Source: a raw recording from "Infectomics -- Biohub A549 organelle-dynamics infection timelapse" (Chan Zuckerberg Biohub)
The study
Live human lung adenocarcinoma A549 cells carrying a fluorescent organelle reporter are imaged in 3D over time on Mantis, a combined label-free and light-sheet microscope, with or without virus. With this marker, 8 uninfected and 8 dengue fields were filmed.

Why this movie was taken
It is one field of many in a survey of organelle dynamics during infection, not chosen for what it shows. Well C2, dengue virus, MOI 5. Top: fluorescence, green = SEC61B (endoplasmic reticulum), magenta = mCherry viral infection sensor. From general knowledge, such sensors are anchored in the ER and move into the nucleus once cut by viral protease. Bottom: label-free phase, same field, one plane. 125 frames, 10 min apart, 4 to 24.67 h after infection (archive's time for the first frame); 0.189 µm per pixel. Magenta was recorded only in frames 1, 7, 9, 11, 13, 15, 17, 19, 23, 25, 27, 29 and 31, so its absence elsewhere is not biological. Fluorescence is a projection that may miss part of the cell depth, shown at gamma 0.7 with fixed contrast; bright parts can saturate. Bleaching, drift and focus are uncorrected.

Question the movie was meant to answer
Do the ER, the sensor (while recorded) and cell shape change during dengue exposure, and if so when and in which cells?

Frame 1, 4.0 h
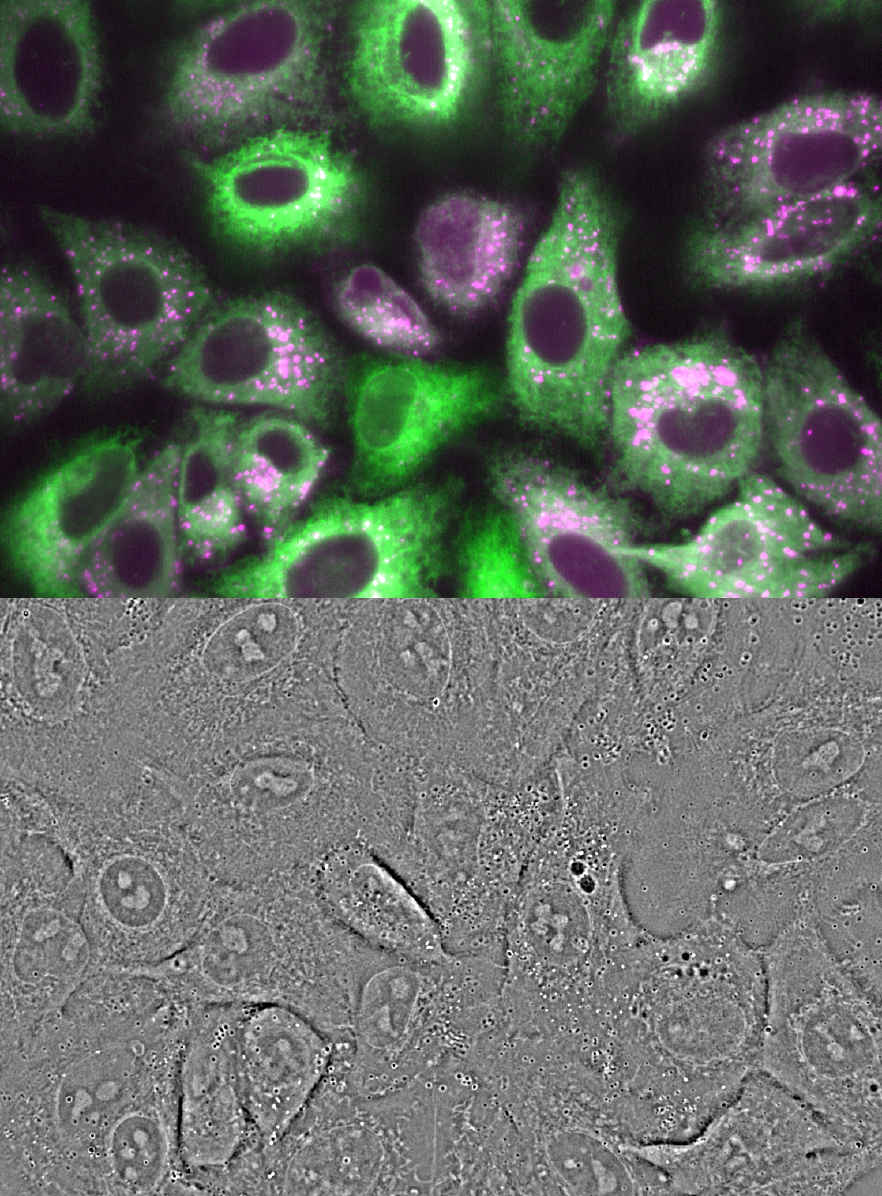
These A549 lung epithelial cells carry tagged SEC61B, a subunit of the channel that threads new proteins into the endoplasmic reticulum (ER). The ER is continuous with the nuclear envelope and normally makes membrane and secreted proteins. Dengue depends on it: from other work, viral RNA is translated there as one polyprotein, NS2B-NS3 protease cuts it, and ER membranes fold into replication compartments. The movie tests whether that takeover shows up as ER reorganisation, sensor entry into nuclei, or changes in cell shape.

At 4 h the cells look largely intact. Most are spread and touch neighbours, with oval nuclei and distinct nucleoli in phase. SEC61B fills the cytoplasm as a fine meshwork, denser around nuclei, and outlines the envelope in some cells. Its level varies widely between cells, as does the sensor's, probably through unequal reporter expression.

The sensor sits mainly in cytoplasmic puncta, often clustered beside the nucleus, while most nuclei carry only a weak, even signal. The puncta could be aggregates or lysosomes, since mCherry resists degradation there. One rounded cell has more sensor signal over its nucleus, but overlying cytoplasm in the projection could explain it. Clear nuclear translocation is therefore not established, which fits a stage before much viral protease has accumulated.

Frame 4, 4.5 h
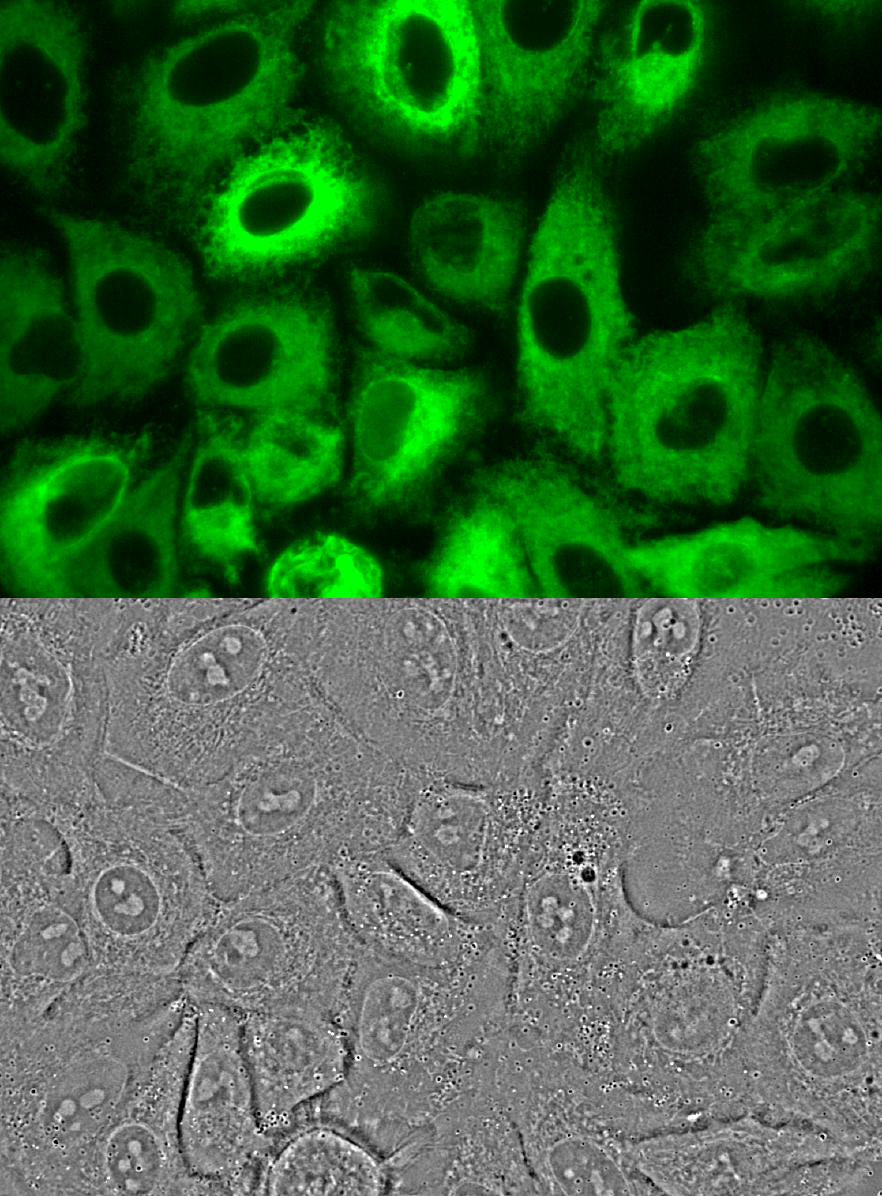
One cell at the lower edge of the field is probably entering mitosis, the clearest change in this half hour. At 4.2 h its ER still surrounds a large oval nucleus. By 4.3 h the SEC61B-free nuclear area has gone and ER fills the cell centre. By 4.5 h the cell has rounded into a compact ball with thick, curved ER bundles, and phase shows thin strands, probably retraction fibres, reaching to its former footprint. In dividing cells, nuclear envelope breakdown merges envelope membrane into the ER while cortical actomyosin tension rounds the cell. Chromosomes are not resolved, so early death remains possible until it divides or fragments. A single cell changing this fast is no evidence of dengue remodelling.

Its neighbours keep their ER meshwork and nuclear outlines. In the rounded cell noted earlier, SEC61B strands also cross the nucleus, supporting overlying or infolded ER as one source of the sensor signal there. The sensor was not recorded now, so its location is untested.

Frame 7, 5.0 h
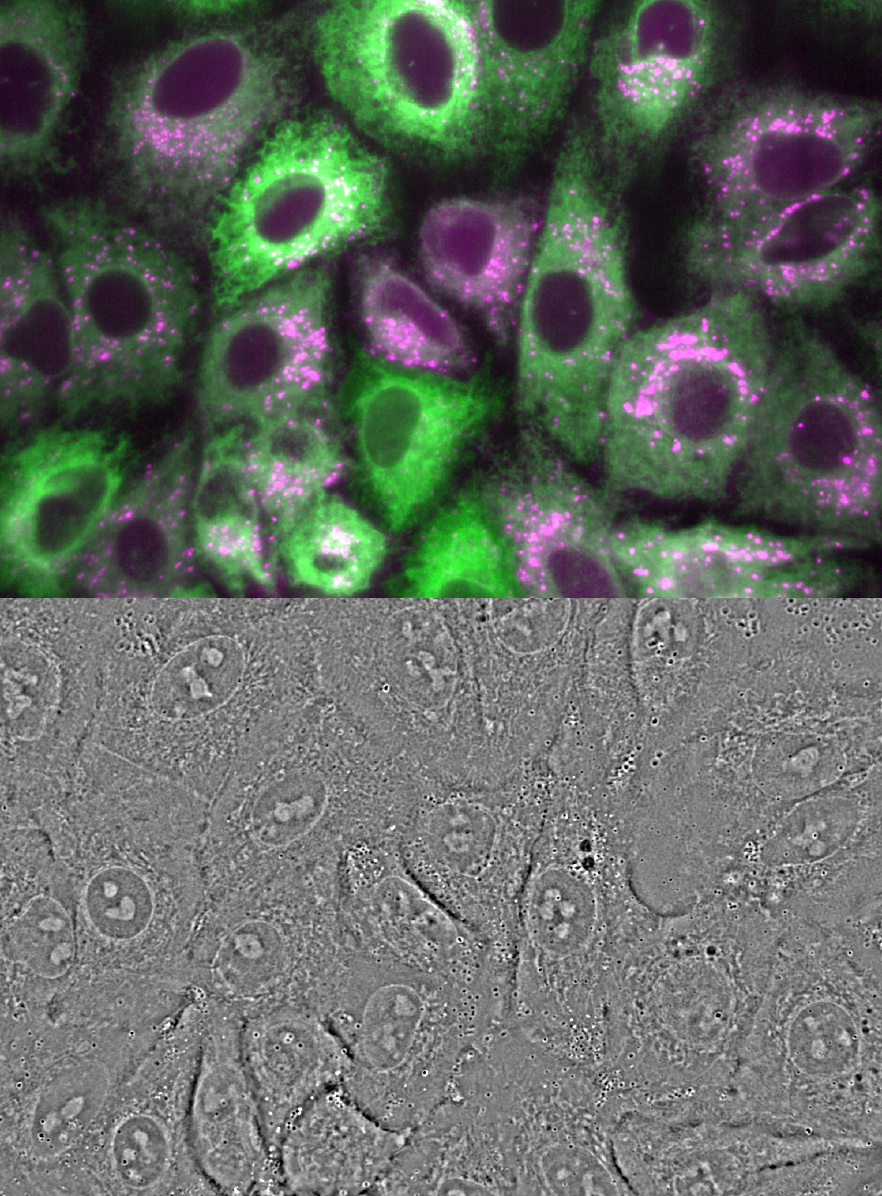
The cell that rounded up at the lower edge is probably leaving mitosis, which makes early death less likely. It stays a ball through 4.7 h, contracts into a smaller, irregular body by 4.8 h, and by 5.0 h is flattening again, with ER around a small SEC61B-poor centre, probably a re-forming nucleus. In dividing cells, ER membrane rewraps the chromosomes as cortical tension falls and adhesions rebuild. Only one presumptive daughter is visible, so a sister beyond the field edge is a guess. About 40 minutes from envelope loss to respreading suits a normal division.

The sensor remains mostly in cytoplasmic puncta. One bright-SEC61B cell has almost no sensor in cytoplasm or nucleus, so the faint nuclear signal elsewhere probably depends on sensor expression rather than uniform background. The small rounded cell's nucleus is still the most sensor-rich, now with few ER strands over it, which weakens the overlap explanation. Because it looked similar at 4 h, new protease cleavage is not shown.

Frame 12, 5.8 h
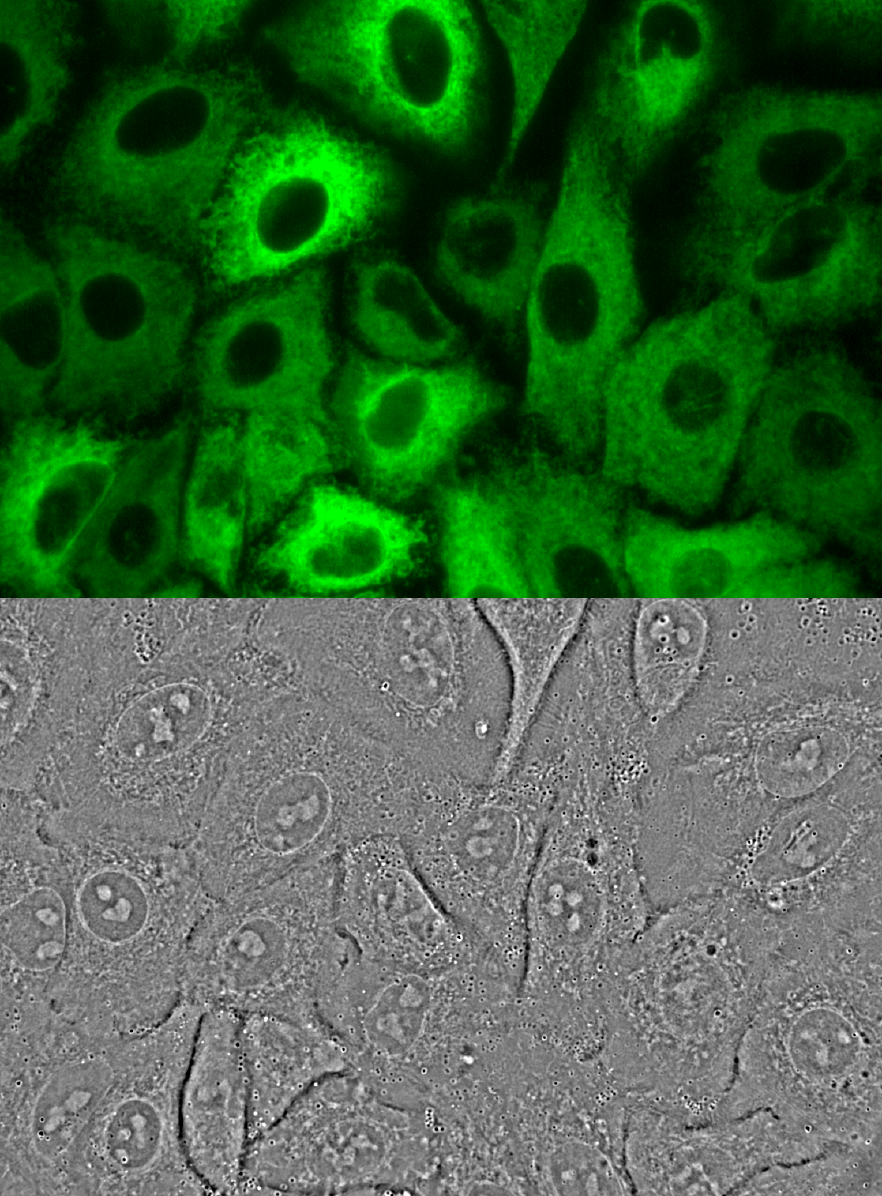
The presumptive post-mitotic cell at the lower edge continues respreading, supporting division over death. Its ER extends outward as a ragged network, and by 5.8 h it surrounds a much larger, lobed SEC61B-poor area. Nuclear import and ER-supplied envelope membrane probably drive this expansion. The lobes could be one irregular nucleus or two nuclei after incomplete cytokinesis; no sister is visible to settle this.

At the upper edge, another cell pulls in its broad lower region, leaving a narrowing, ER-filled tail by 5.8 h, with sharp phase borders. Most of this retraction occurs after 5.5 h. Actomyosin contraction and adhesion release probably drive it, during migration or early mitotic rounding; its nucleus is now out of view. Infection need not be involved.

At 5.7 h, the sensor still sits mostly in cytoplasmic puncta, and the small cell's nucleus remains the most sensor-rich without a clear rise. Neighbouring cells keep their ER meshwork, so neither widespread protease cleavage nor dengue-type ER remodelling is evident yet.

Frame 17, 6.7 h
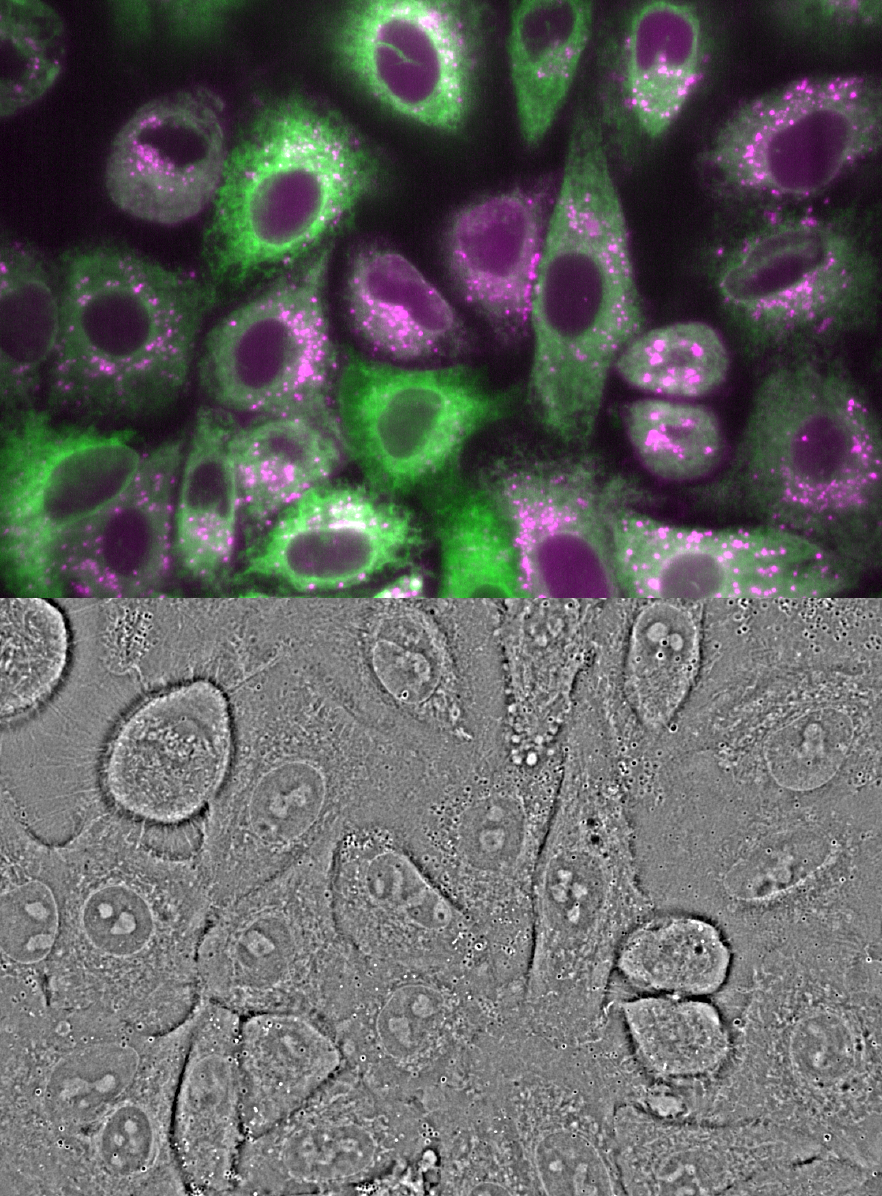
A cell right of centre completes a visible division, the clearest yet in this field. It breaks down its nuclear envelope between 6.0 and 6.2 h and is round by 6.3 h, with ER excluded from a central slit, probably the metaphase chromosome plate. It is elongated and waisted at 6.5 h, and a cleft separates two daughters by 6.7 h. Spindle forces part the chromosomes and an actomyosin ring drives such furrowing. Sensor puncta pass to both daughters as discrete bodies, fitting aggregates or lysosomes, so their mitotic rearrangement is not protease release.

Another cell at upper left rounds after 6.3 h, leaving retraction fibres around an irregular ER-free centre by 6.7 h, probably near metaphase. The tailed cell at the upper edge withdraws, blebs at 6.2 h, then re-extends with a visible nucleus, which favours division over migration, though any cleavage was out of view.

Some non-dividing cells begin to gain diffuse nuclear sensor: the nucleus of the bright-SEC61B upper cell rises by about a quarter from 5.7 to 6.7 h, while the puncta stay outside. Release of sensor by early viral protease would do this, but the rise is still small. No cell shows ER collapse, and dengue exposure has not stopped division across the field.

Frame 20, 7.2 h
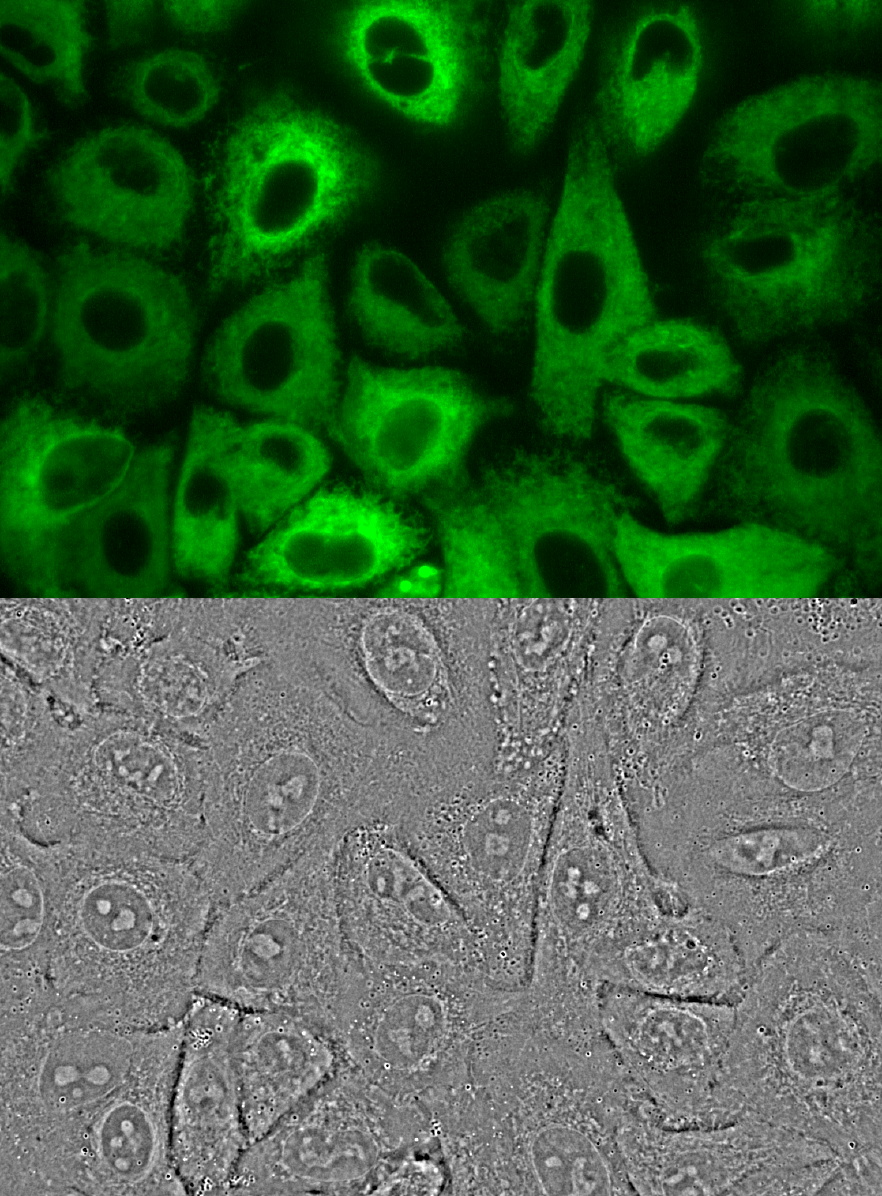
Two divisions are finishing, and their daughters are rebuilding interphase organisation. The rounded upper-left cell splits into two round bodies by 6.8 h, each with a narrow ER-free centre. Both are flattening by 7.0 h. Another rounded cell at the upper-left edge probably divides too, but lies partly out of view.

The daughters right of centre flatten against each other, and ER encloses their enlarging nuclei. By 7.2 h phase shows several small dense bodies inside, probably re-forming nucleoli. At 7.0 h a diffuse sensor signal fills these new nuclei while the puncta stay outside. Nuclear import of a freed, soluble sensor pool would explain this. Mitosis alone is a poor explanation, because daughter nuclei in an uninfected field stay as sensor-poor as their mother's.

Non-dividing neighbours are also gaining nuclear sensor: the nucleus-to-cytoplasm ratio is about 0.7 at 7.0 h, up from 0.5 at 4 h, whereas uninfected nuclei stay near 0.5 to 0.6. This fits early viral protease activity cutting the sensor from the ER. Their ER meshwork is not visibly remodelled.

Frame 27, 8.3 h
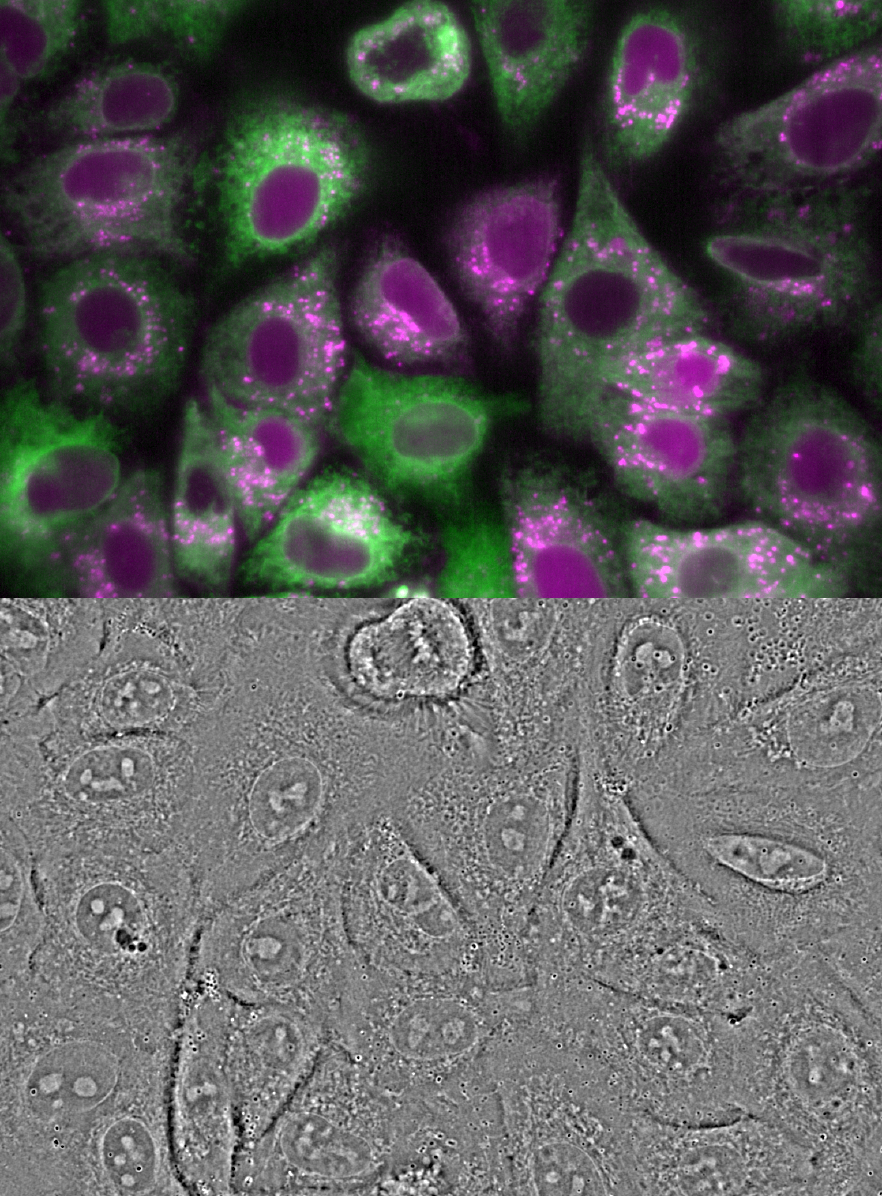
Freed sensor is now accumulating in nuclei across much of the field, in cells that have not divided as well as in daughters. The median nucleus-to-cytoplasm ratio reaches about 0.9 at 8.3 h, from 0.7 at 7.0 h, while uninfected nuclei stay below 0.5. Viral protease cutting the ER-anchored sensor is the likely cause. The lens-shaped cell and the large triangular cell lag, so timing varies between cells. The ER meshwork persists.

Another cell, at the upper edge, enters mitosis and probably reaches metaphase. Its nucleus, crossed by an ER-lined fold, is intact at 7.7 h. By 8.0 h the nuclear outline has gone and ER covers the former nuclear area. The cell is round by 8.2 h, and at 8.3 h retraction fibres surround it and phase shows a central bar, probably aligned chromosomes. Its sensor puncta persist, but the ER-free centre now looks poorer in sensor than the nucleus did at 7.7 h, because envelope breakdown disperses a soluble nuclear pool.

The daughters right of centre keep spreading and thinning: the cleft between them fades and their ER dims. By 8.0 h their nuclei carry two to three times the sensor signal of their mother's nucleus at 5.7 h, more than re-import of her nuclear pool seems able to give.

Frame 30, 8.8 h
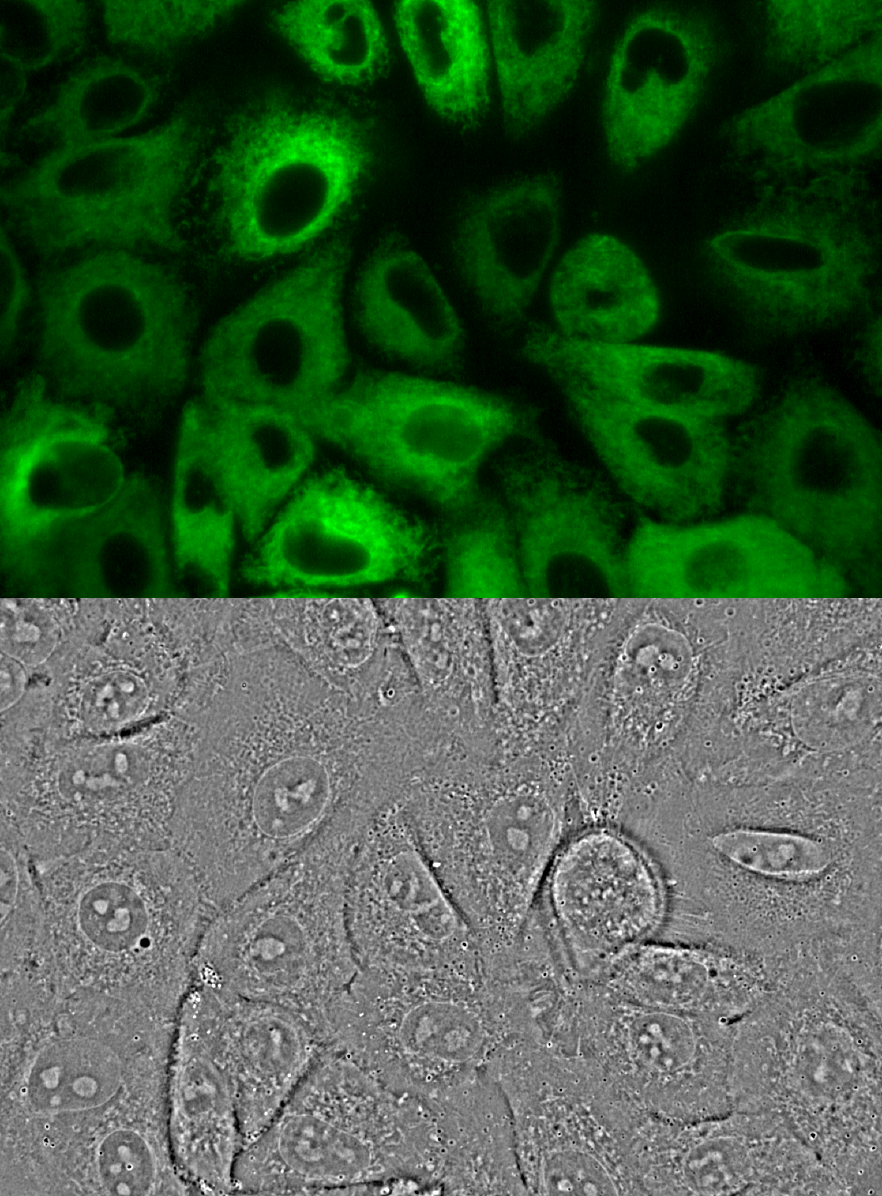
Sensor keeps moving into nuclei: by 8.7 h the median nucleus is about as sensor-rich as the cytoplasm around it, and the non-dividing upper cell with bright SEC61B has roughly doubled its nuclear signal since 4 to 6 h. Uninfected nuclei show no such change, so viral protease activity is the likely source.

The upper-edge cell completes division. Its ER-free centre was sensor-poor at 8.3 h. Two daughters are present by 8.5 h, and by 8.7 h they are flattening, with diffuse sensor back inside the re-forming nucleus, most clearly in the left daughter. By 8.8 h ER wraps and partly divides that daughter's lobed nucleus. The already freed sensor is probably re-imported once the envelope seals.

The large triangular cell beside the earlier daughters enters mitosis. Its nucleus is intact and still sensor-poor shortly before; by 8.7 h the nuclear outline is gone, ER and scattered puncta occupy the centre, and the margins have retracted. By 8.8 h it is a ball around a small ER-poor centre, probably containing chromosomes. Low nuclear sensor in a dividing cell suggests infection or cleavage came later here, or less strongly. The upper earlier daughter now reaches toward the vacated space, by spreading or simply by being uncovered.

No ER reorganisation is evident in non-dividing neighbours by 8.8 h.

